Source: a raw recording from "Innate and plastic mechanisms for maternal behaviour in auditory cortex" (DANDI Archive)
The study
The authors image calcium in excitatory or inhibitory neurons of the auditory cortex of female mice while playing pure tones, recorded pup distress calls, or calls morphed in tempo. Virgin females can learn to retrieve pups while co-housed with a mother and litter; the study asks how much cortical sensitivity to pup calls is innate and how experience and oxytocin shape it.

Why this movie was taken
It is one of many recordings made to measure how single neurons respond to sounds. It shows the left auditory cortex in vivo of a pup-experienced (co-housed) virgin female, C57BL/6, during pure tones in half-octave steps. Sound times are not stored. Two-photon imaging of a calcium indicator (type not recorded) in inhibitory neurons; a cell brightens as calcium rises with firing. One grey panel, about 0.26 s per frame, 0 to 58.11 s, excerpted from a longer recording (raw frames 59-292 of 1450). A 7-frame (1.8 s) running mean and slight smoothing blur fast changes; flickering grain is photon noise. Contrast is fixed; motion and bleaching are uncorrected. Scale not recorded; the picture may be rotated or mirrored. The excerpt was not chosen for its content and may be uneventful.

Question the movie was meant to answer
Do individual inhibitory neurons change brightness during the tone session, and if so which, when and for how long?

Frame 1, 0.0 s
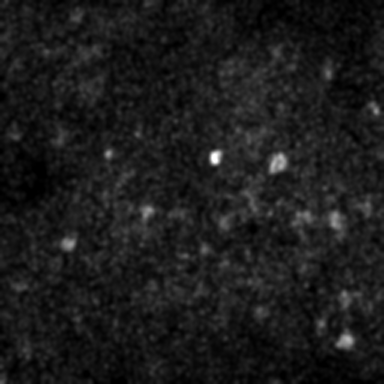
This is a thin optical section through the auditory cortex of a living mouse, in which the calcium indicator is restricted to inhibitory neurons. These GABA-releasing cells are a minority in cortex, which fits the dozen or so scattered bodies seen here; the unlabelled excitatory neurons between them are invisible. In auditory cortex generally, tones drive thalamic and local excitatory inputs onto interneurons. Their spikes open voltage-gated calcium channels, and the interneurons' GABA then limits the size, timing and tuning of their neighbours' responses. The tone series probes which of these cells respond to which frequencies, a baseline for asking how pup experience shapes cortical inhibition.

At the start, one compact cell is by far the brightest, and its larger neighbour shows a bright rim around a dimmer centre, as expected when indicator fills cytoplasm but is largely kept out of the nucleus. Several other somata are moderately bright, and the faint haze between them probably comes from dendrites, axons and out-of-focus cells. Brightness in one frame mixes calcium with indicator amount and focal depth, so the brightest cell may be firing, heavily expressing or in poor health. Only changes against each cell's own baseline will separate these.

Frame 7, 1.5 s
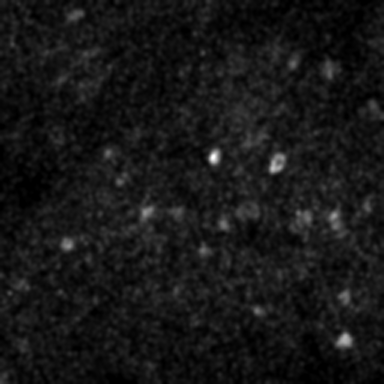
The tissue probably shifted slightly in depth here, so most of these changes are poor evidence of firing. Several cells change together and in opposite directions. A faint ring-shaped soma emerges from about 1.0 s where a branched process had been, as if the optical section moved from a dendrite into a cell body. Two small cells, one near the upper edge and one left of centre, also come into view, while the cell at the far right fades and the background haze thins. The ring-shaped neighbour of the brightest cell keeps its rim but becomes narrower and dimmer, with a more distinct dark centre, which also suggests a new slice through the same soma.

Breathing, or a movement by the mouse if it was awake, could do this. The running mean could spread one quick shift over these frames. Tone-evoked calcium in the newly visible cells remains possible, but firing alone would not easily change cell outlines. The brightest cell dims by roughly a fifth as its outline narrows; falling calcium could do that, but its ring-shaped neighbour dims by a similar fraction, which favours the change of slice.

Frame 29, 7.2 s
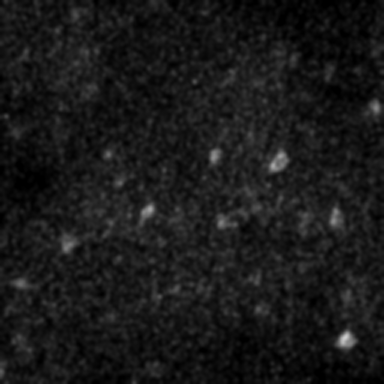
The brightest inhibitory neuron loses much of its signal, the best candidate so far for a real calcium change. It stays bright to about 3.3 s, drops clearly by 4.4 s and has lost more than half its brightness by 7.2 s, while its ring-shaped neighbour remains bright. A fall over seconds would fit a cell that fires less while pumps and buffers clear its calcium; high indicator expression alone would not produce it.

Focus is still a rival explanation, because the section is moving again. The faint ring-shaped soma gives way to a branched process by 3.3–4.4 s, the small cell below it disappears, and by 7.2 s the far-right cell has returned and the upper cells have faded. The far-right cell's return recalls 0 s, but the finer processes elsewhere do not match that view, so this is not a simple return to the earlier depth and cannot be used to rule focus out. The bright cell's outline also thins as it dims, as it would if the section were leaving its widest part. No tone can be assigned to the change.

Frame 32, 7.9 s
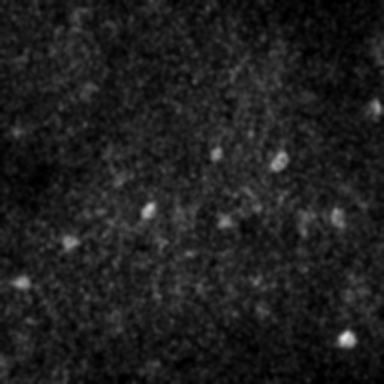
Two inhibitory neurons begin to brighten while the tissue shifts in depth again, so rising calcium and a new slice are mixed. The cell near the left edge roughly doubles in brightness and the oval cell left of centre gains about 40%, so both are candidates for a calcium rise, but the left-edge cell also becomes rounder and the oval cell loses the process trailing from its soma and becomes fuller. The background haze rises at the same time, which could come from active processes or from the move to a new depth.

Other outlines change together. The triangular cell between these two grows more compact and somewhat brighter, the ring-shaped neuron loses its tapered end, and the right-hand spindle-shaped cell broadens and shows a dimmer centre, probably its nucleus. A small cell left of centre and two near the upper right fade meanwhile. The changes build over about 0.7 s, but the running mean could stretch a faster shift to that length.

The previously brightest cell stays dim and shrinks slightly. Its earlier fall has not reversed, but the continued change in outline makes focus a stronger rival to falling calcium.

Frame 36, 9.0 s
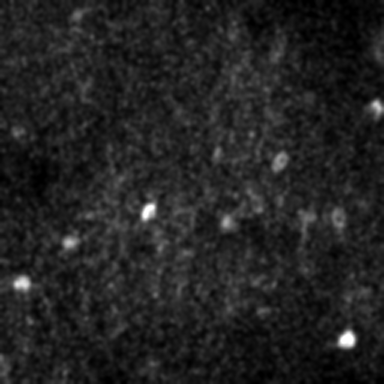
Several widely separated inhibitory neurons brighten together, so a shared rise in calcium is possible, although the section is still changing depth. From 7.9 to 9.0 s the left-edge cell and the oval cell left of centre gain most, and the lower-right, far-right and paler triangular cells also rise. The oval and lower-right cells largely keep their outlines, which makes them better candidates for firing than the left-edge cell, which keeps rounding as it brightens. A tone or a change in arousal could drive such cells together, but no sound can be assigned, and the running mean hides the true onset. The haze between the somata climbs too, as expected either if many labelled processes are active or if the section has reached a more densely labelled depth.

Meanwhile the ring-shaped neuron dims, the right-hand spindle-shaped cell becomes a thin ring around a dark centre, and a process sharpens below its neighbour; the last two point to a new focal plane. The originally brightest cell shrinks to a faint sliver, which weakens my earlier reading of its fall as mainly declining calcium: its soma is probably leaving the section.

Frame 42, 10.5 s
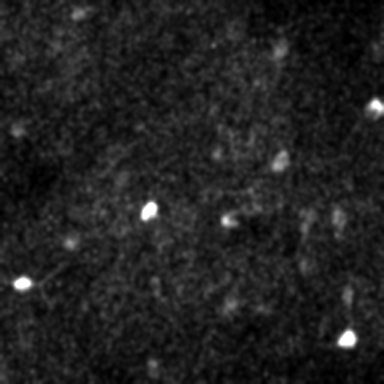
The oval, left-edge and far-right inhibitory neurons continue to brighten, so a calcium rise lasting a second or more remains possible, but the section is still moving through the tissue. The far-right cell gains most, reaching display white by about 10.5 s. The oval cell gains mostly by about 9.7 s and then levels off, though it has reached display white, which would hide any further rise. It now looks broader as well as brighter, so it is a weaker candidate for pure firing than I suggested at 9.0 s. The paler cell between the oval and left-edge cells dims over the same period, which argues against one uniform network activation.

Anatomy points to focus: a thin process, probably a dendrite, appears beside the left-edge soma from about 9.7 s as that soma flattens, a spindle-shaped structure emerges above the lower-right cell, and a body comes into view above the ring-shaped neuron. The ring-shaped neuron fills its dark centre, while the right-hand cell loses its clear ring. The central cell brightens into a crescent, so its gain is also ambiguous. The originally brightest cell stays faint.

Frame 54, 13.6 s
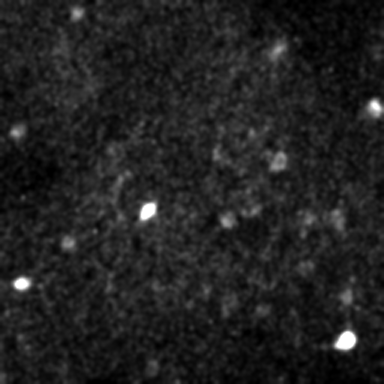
The tissue is still drifting in depth, but more gently, and the central inhibitory neuron now gives the clearest decline. It peaks near 11.5 s, then dims steadily through 13.6 s. A decay over about 2 s would fit calcium being pumped out after firing slows. However, its crescent also becomes a compact, rounder spot, so the section may simply be leaving its brightest part.

Neighbouring anatomy favours drift: a curved process, probably a dendrite, appears above the oval neuron from about 12.0 s, the process beside the left-edge soma largely fades, and the ring-shaped neuron regains its dim centre. The lower-right soma keeps broadening and brightening to about 13.3 s, and a thin process extending sideways from it is clearest around 12.0–13.1 s, which again could be a new slice.

The oval, left-edge and lower-right neurons remain at display white, so smaller changes in them would be hidden. The far-right cell passes its peak near 11–12 s and starts to fade, while a small cell near the upper edge and a rounded cell high on the left edge are still brightening. These staggered times fit cells being crossed at slightly different depths, or independent firing, better than one tone response shared by all.

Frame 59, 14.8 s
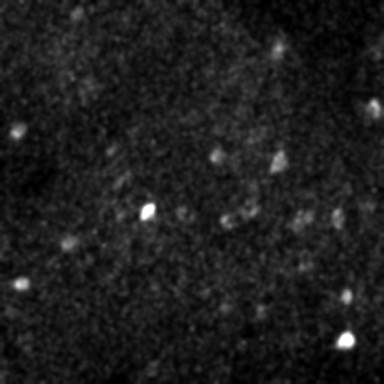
The bright inhibitory neurons begin to fade as the section moves through the tissue again, so focus explains most of these changes better than firing. The left-edge and far-right neurons each lose over 40% of their brightness, and the oval and lower-right neurons, though still at display white in their centres, shrink in bright area. The left-edge cell keeps its flattened outline, which would fit decaying calcium after firing slows. The central neuron turns from a compact spot into a crescent around a dark centre by 14.3 s, much as it looked around 10.5 s, so its decline to 13.6 s was probably at least partly a change of slice. The ring-shaped neuron fills in and regains a tapered end, and the compact cell beside it, brightest of all at 0 s, re-emerges from a faint streak. A faint ring, probably another soma, appears right of the oval neuron, and the far-right cell thins to an arc.

Two cells rise against this trend. The small cell above the lower-right soma brightens, mostly by about 14.3 s, which could be a calcium rise, but it also becomes more compact, so it may be entering focus. The rounded cell high on the left edge reaches its brightest near 14.6 s; its outline changes too, so depth remains possible.

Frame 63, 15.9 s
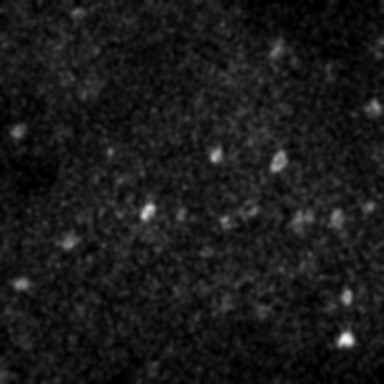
The brightest inhibitory neurons of the past several seconds dim together, so a shared fall in calcium is possible, but the section is still moving. The left-edge neuron gives the best case: it continues the decline seen by 14.8 s, fading gradually with little change in outline, as if calcium were being cleared after firing slowed. The oval neuron drops below saturation from about 15.4 s and shows two bright patches with a dimmer band between them, while the lower-right neuron's base becomes notched; both could be new slices through the somata. The far-right cell and the rounded cell high on the left edge fade too, and the haze thins. The small cell above the lower-right soma peaks near 15.4 s and then starts to fall.

Other cells favour focus. The ring-shaped neuron regains its dark centre, the compact cell to its left keeps returning and sharpens, the central crescent shrinks to a spot, and a small body appears near the far-right edge. The oval, left-edge, lower-right and far-right cells also rose together around 9.0 s, when the compact cell was disappearing, so they may share either activity or the depth at which they are brightest.

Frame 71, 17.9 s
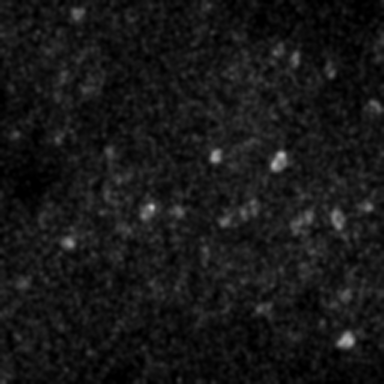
The optical section keeps moving through these inhibitory neurons, and the change in depth now explains the shared dimming better than a common fall in calcium. The oval neuron loses brightness mostly by 16.9 s, then shows a dim interior with one bright spot at its upper end, probably a slice nearer its nucleus. The left-edge neuron fades almost into the haze by 17.9 s, as do the small cell above the lower-right soma and a rounded cell higher on the left edge. Meanwhile two small bodies emerge near the upper right, the right-hand cell opens into a clear ring, and the paler cell between the oval and left-edge neurons becomes compact and slightly brighter.

The left-edge decline, my best case for calcium clearance at 15.9 s, is therefore weaker, although slower firing could still contribute. The ring-shaped neuron brightens modestly from about 17.2 s, mainly along its rim; a small calcium rise is possible, but so is a brighter slice.

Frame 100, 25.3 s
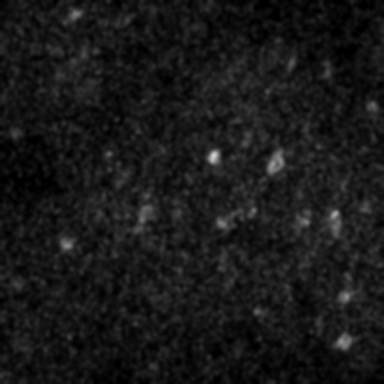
The small inhibitory neuron above the lower-right soma gives the strongest calcium candidate so far. It is faint through 21.5 s, becomes a bright, compact oval by 22.8 s, then fades through 24.1 s to a weaker spot at 25.3 s. This faster rise and slower fall fits a burst of spikes letting calcium in, followed by clearance over a few seconds. Focus explains it less easily: at 22.8 s the small far-right cell and the paler cell left of centre look much as they did at 17.9 s, yet this neuron was dim then. It also brightened around 14.3 s, so it may respond repeatedly, but no tone can be assigned and its changing outline leaves some doubt.

The lower-right soma brightens by 20.5 s and declines after 21.5 s, a weaker candidate because its shape changes too. Drift still accounts best for the oval neuron blurring into the haze and the ring-shaped neuron dimming as its dark centre, probably the nucleus, sharpens.

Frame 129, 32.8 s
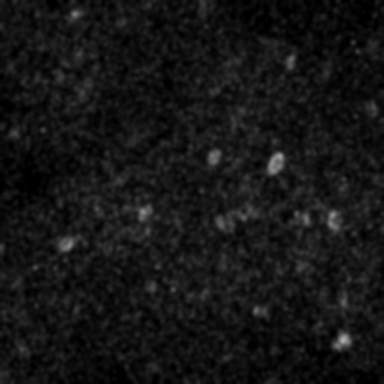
No inhibitory neuron shows a strong new calcium transient here; drift in depth remains the better explanation for most changes. The small cell above the lower-right soma, my strongest candidate at 25.3 s, fades to a low level by about 27 s, as expected once calcium is cleared. It then returns weakly around 29.5–31 s before fading again. A small second response is possible, but from 29.2 s it is a thin streak rather than a round spot, so the section is probably cutting a different part of it.

The compact neuron left of the ring-shaped cell is now the most ambiguous case. It dims by 29.2 s, partly recovers by 31.5 s, then drops again by 32.8 s. Fluctuating firing could do this, but the cell ends broader with a dimmer interior, as if cut nearer its nucleus. The ring-shaped neuron fills in by 27.9 s and stays bright, with its pale centre clearest again at 31.5 s.

Anatomy supports drift: faint strands, probably dendrites, appear beside the right-hand cell around 29.2–30.2 s and then vanish, while the smaller of the upper-right pair comes and goes.

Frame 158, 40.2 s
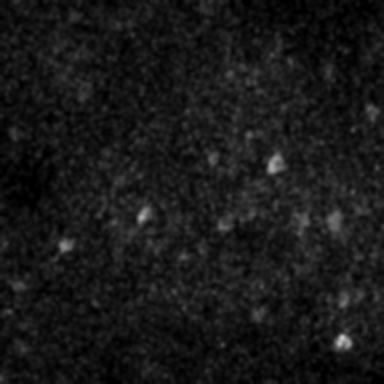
The optical section keeps drifting through these inhibitory neurons, and no cell shows an unambiguous calcium transient. The ring-shaped neuron stays bright, but a thin process, probably a dendrite, appears at its upper end by 36.4 s, is clearest at 37.6 s, then fades as the soma becomes triangular. The right-hand cell loses its internal structure and blurs by 40.2 s, and the two small upper cells sink into the haze.

The compact neuron left of the ring-shaped cell dims steadily to 36.4 s and recovers only slightly. Calcium clearance after firing slowed could do this, but its interior was already changing, so it is probably leaving focus too. Farther left, a patchy soma, probably the oval neuron of earlier, brightens to a modest peak near 38 s, then falls back, ending as a compact spindle. The left-edge and far-right cells rise faintly with it and also fall back. These cells rose together around 9.0 s, so a weak shared drive or a brief approach to the same depth could explain both.

The small cell above the lower-right soma reappears modestly at 34.0 s, then weakens by 36.4 s. A small repeat response is possible, but its elongated outline does not settle the question.

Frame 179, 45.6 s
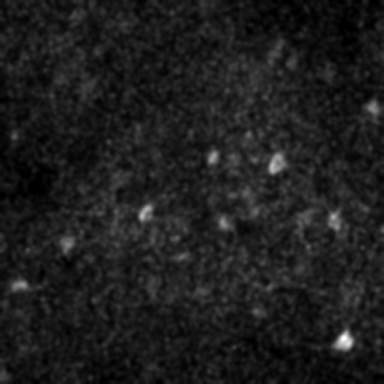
The compact inhibitory neuron left of the ring-shaped cell now gives one of the better candidates for a calcium rise. It is faint at 40.2 s, climbs about fourfold to a peak near 43.0 s, and is clearly dimmer by 44.5 s. A climb of nearly 3 s suggests sustained or repeated firing more than one brief burst, followed by calcium clearance. The rise is the stronger part: the soma stays rounded as it brightens, the ring-shaped neuron stays triangular, and the compact cell ends brighter than around 27 or 31 s, when the surrounding anatomy looked most alike. The fall is less secure, because the compact cell thins to a sliver while the ring-shaped neuron turns oval, so drift probably contributes.

The lower-right soma brightens briefly near 41 s, while the left-edge and far-right cells rise faintly; this could be a weak shared event or another touch of the depth seen near 9 s. By 45.6 s the section has shifted again. The left-edge soma reappears with a thin sideways process, probably a dendrite. The patchy soma, after fading, returns with a dimmer centre, and the lower-right soma becomes a bright triangle. The fine structure around them now resembles that near 10–12 s, so their shared brightening is probably mostly a partial return to an earlier depth.

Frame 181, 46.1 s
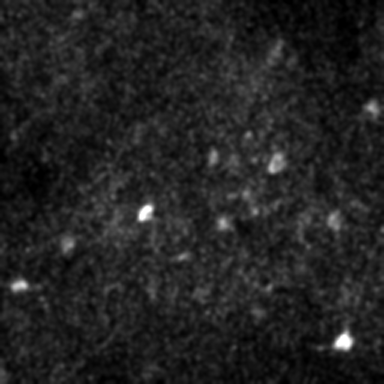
The patchy soma left of centre, probably the oval neuron of my earlier notes, brightens sharply, so a calcium rise is possible, though a return to an earlier depth now explains the whole scene better. At 45.6 s it is a moderately bright rim around a dim centre. The rim strengthens by 45.8 s, and most of the soma reaches display white by 46.1 s, in the same place and with nearly the same outline. A volley of spikes could do this, although the running mean blurs the onset and the filled centre could also mean a slice away from the nucleus.

The left-edge, lower-right and far-right neurons rise with it, the first two largely keeping their shapes, and the haze climbs as well. The paler cell between the oval and left-edge cells barely changes, and the compact neuron left of the ring-shaped cell dims, so this is not a uniform brightening. The same four rose, and the compact cell sank, around 9.0 s, again with rising haze. The faint processes between the bright cells also resemble those of 9–13 s more than those of the seconds just before, as expected for a repeated return to one depth. Shared drive during that movement could still add to it. The right-hand cell meanwhile dims and loses its angular outline, and a process beside the lower-right soma becomes clearer.

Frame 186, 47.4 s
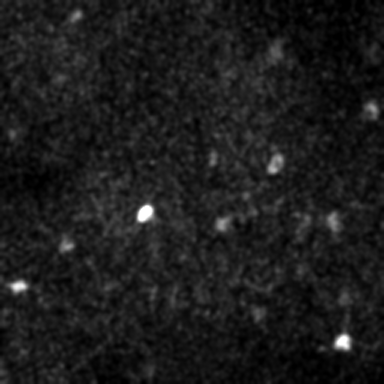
The oval neuron left of centre keeps brightening while its surroundings fade, so raised calcium remains possible. Its last dimmer patch fills by about 46.6–46.8 s, and it then stays a smooth, saturated oval through 47.4 s. Sustained firing, or slow clearance after a volley, could hold it there, but display white hides any peak or early decay. A slice through nucleus-free cytoplasm would also look filled.

The other bright neurons peak one after another: the lower-right cell near 46.3 s and the left-edge cell near 46.6–46.8 s, with both dimming by 47.4 s. Staggered firing could do this, but so could a moving section that crosses the brightest part of each soma in turn. The lower-right soma loses its triangular top and becomes compact as a faint process and body emerge above it, pointing to another depth change. The ring-shaped neuron's dark centre sharpens, the streak between the oval and central cells, probably a dendrite, disappears by about 47.1 s, and the central cell broadens. The compact neuron left of the ring keeps dimming, which fits calcium clearance or loss of focus equally well.

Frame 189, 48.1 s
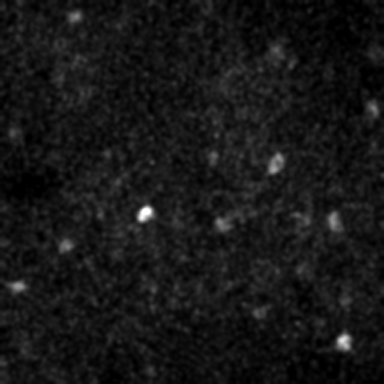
The left-edge inhibitory neuron now fades steadily, the clearest candidate for falling calcium in this interval. It dims at each step from 47.4 to 48.1 s while largely keeping its flattened soma and short sideways process, as expected if firing has slowed and pumps are clearing calcium. With its rise around 46 s, this would make an event of about 2 s, although the running mean blurs both ends.

The lower-right neuron also loses much of its saturated area, and the oval neuron, still mostly at display white, begins to dim at its lower end by about 47.9–48.1 s. The three could share declining activity, but the paler cell, the ring-shaped neuron and the background haze dim too, more modestly, which points to a change in depth or light collection. The far-right soma narrows, and a faint strand, probably a dendrite, becomes clearer beside the central cell, so the section is still moving.

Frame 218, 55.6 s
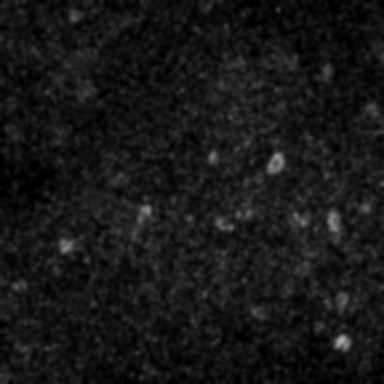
The oval inhibitory neuron ends its bright episode, and the early fall could be calcium being cleared after firing slowed. It drops from display white to moderate brightness by 49.4 s, still oval and in place, while the ring-shaped neuron holds its brightness. It dims further by 50.7 s, then stays low. Counted from half-height on each side, its event lasted about 2.5 s, some of it added by the running mean and by saturation. The left-edge neuron sinks toward the haze by 49.4 s too, which fits shared drive ending.

Depth remains a strong rival: by 55.6 s the oval cell has a process trailing below it, as in the dim view before 7.9 s, so its later low level probably belongs partly to another slice. The central neuron also breaks into patches.

A small cell near the upper edge now rises on its own, peaking near 49.7 s and fading over the next two or three seconds. The lower-right neuron dims by 49.4 s, recovers to a peak near 51.5 s, then declines. The compact neuron beside the ring-shaped cell also brightens by 50.7–51.7 s and fades slowly, and the small cell above the lower-right soma reappears faintly. All are possible calcium rises, with no assignable tone; the upper-edge cell is the most distinct, because its neighbours are not brightening with it.

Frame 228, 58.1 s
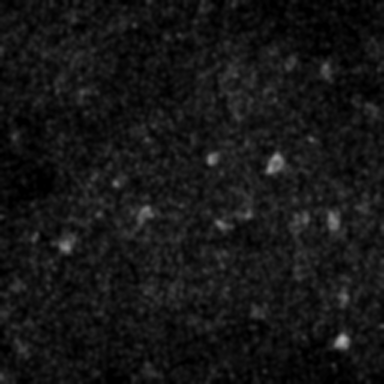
Two inhibitory neurons give modest candidate calcium rises here. The compact cell left of the ring-shaped neuron changes little until about 57.3 s, then brightens by 58.1 s, where the excerpt ends before any decay can be seen. Renewed firing could do this, but the soma also becomes rounder and fuller as the ring-shaped neuron turns from oval to triangular around its persistent dark centre, so a new slice explains it as well. The small cell above the lower-right soma strengthens slightly to about 57.6 s and then weakens, but it narrows as well.

Other anatomy supports slow drift. The oval neuron loses its trailing process and broadens, the central neuron shrinks, and a faint strand, probably a dendrite, shows below the small cell around 57.3–57.6 s. The lower-right soma stays bright but loses its notch.

Over the excerpt, the small cell near 22.8 s is the best candidate for activity, followed by the compact cell near 43 s. The oval cell's episode from about 46 to 48.5 s is weaker, because the surrounding anatomy returned with it to the view of 9–13 s. None is proven tone-evoked without sound times and motion correction.

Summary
GABA-releasing interneurons in auditory cortex receive sound-driven excitation and limit when and how strongly their neighbours fire. Their spikes admit calcium, which the indicator reports until pumps and buffers clear it. Here, the imaged section also moved repeatedly through the somata, so brightness mixed calcium with depth.

A compact cell was brightest at 0 s but faint by about 9–10.5 s. Meanwhile, the oval, left-edge, lower-right and far-right neurons became very bright and the haze rose; they dimmed from about 14 to 18 s as the compact cell returned. The small cell above the lower-right soma brightened around 14–16 s, then flared again at 22–23 s and faded over a few seconds. The compact cell rose again, peaking near 43 s. The oval, left-edge, lower-right and far-right neurons brightened together near 46 s and faded in sequence, the lower-right cell first and the oval cell last, by about 49 s. A cell near the upper edge peaked alone near 49.7 s. The ring-shaped neuron remained visible throughout, usually around a dark centre, probably its nucleus.

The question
Partly. Individual inhibitory neurons clearly change brightness, but the movie does not show that firing caused most changes or that tones drove any. The best candidate is the small cell (rise 21.5–23 s, above half-height for about 3.5 s): it was dim at other times when the surrounding anatomy looked the same. Its 14–16 s episode is similar in size but came during a depth change. Next are the compact cell (rise from 40.2 s, peak near 43 s, about half by 44.5 s) and the upper-edge cell (near 49.7 s, about 2 s). The large shared episodes at about 8.5–15.5 s and 45.5–48.5 s are confounded by depth, including the oval cell's second event, which lasted about 2.5 s at half-height. Smoothing over 1.8 s lengthens every event, saturation hides peaks, and sound times are missing.

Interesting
1. Two groups appear to alternate. The compact cell is brighter at 0, 17.9 and 43 s; the oval, left-edge, lower-right and far-right cells dominate at 10.5 and 46.1 s. Opposing interneuron types could do this, but I favour two recurring depths: even outside the bright cells, the fine structure near 46–47 s matches 9–13 s better than the seconds between, and small upper-right cells vanish in both episodes. Fast volumetric imaging with a calcium-independent marker and cell-type labels would decide.

2. Shared brightening near 9 and 46 s accompanies tissue shifts. In other cortical recordings from awake mice, movement displaces the focal plane by several micrometres [PMC7318612], and auditory cortex interneurons vary in how arousal and running affect them [PMC10216262]. Movement could therefore shift the tissue and change firing at once, so motion need not exclude activity. This is speculative; recording running, pupil and breathing, with and without tones, would test it.

3. The small cell may be active repeatedly. In another recording of the same field in this mouse, made during tempo-morphed pup calls, it also flares for about 2 s while its lower-right neighbour barely changes. Without sound times this shows independence from that neighbour, not a preference for tones or calls; motion-corrected imaging with logged sounds would show what drives it.

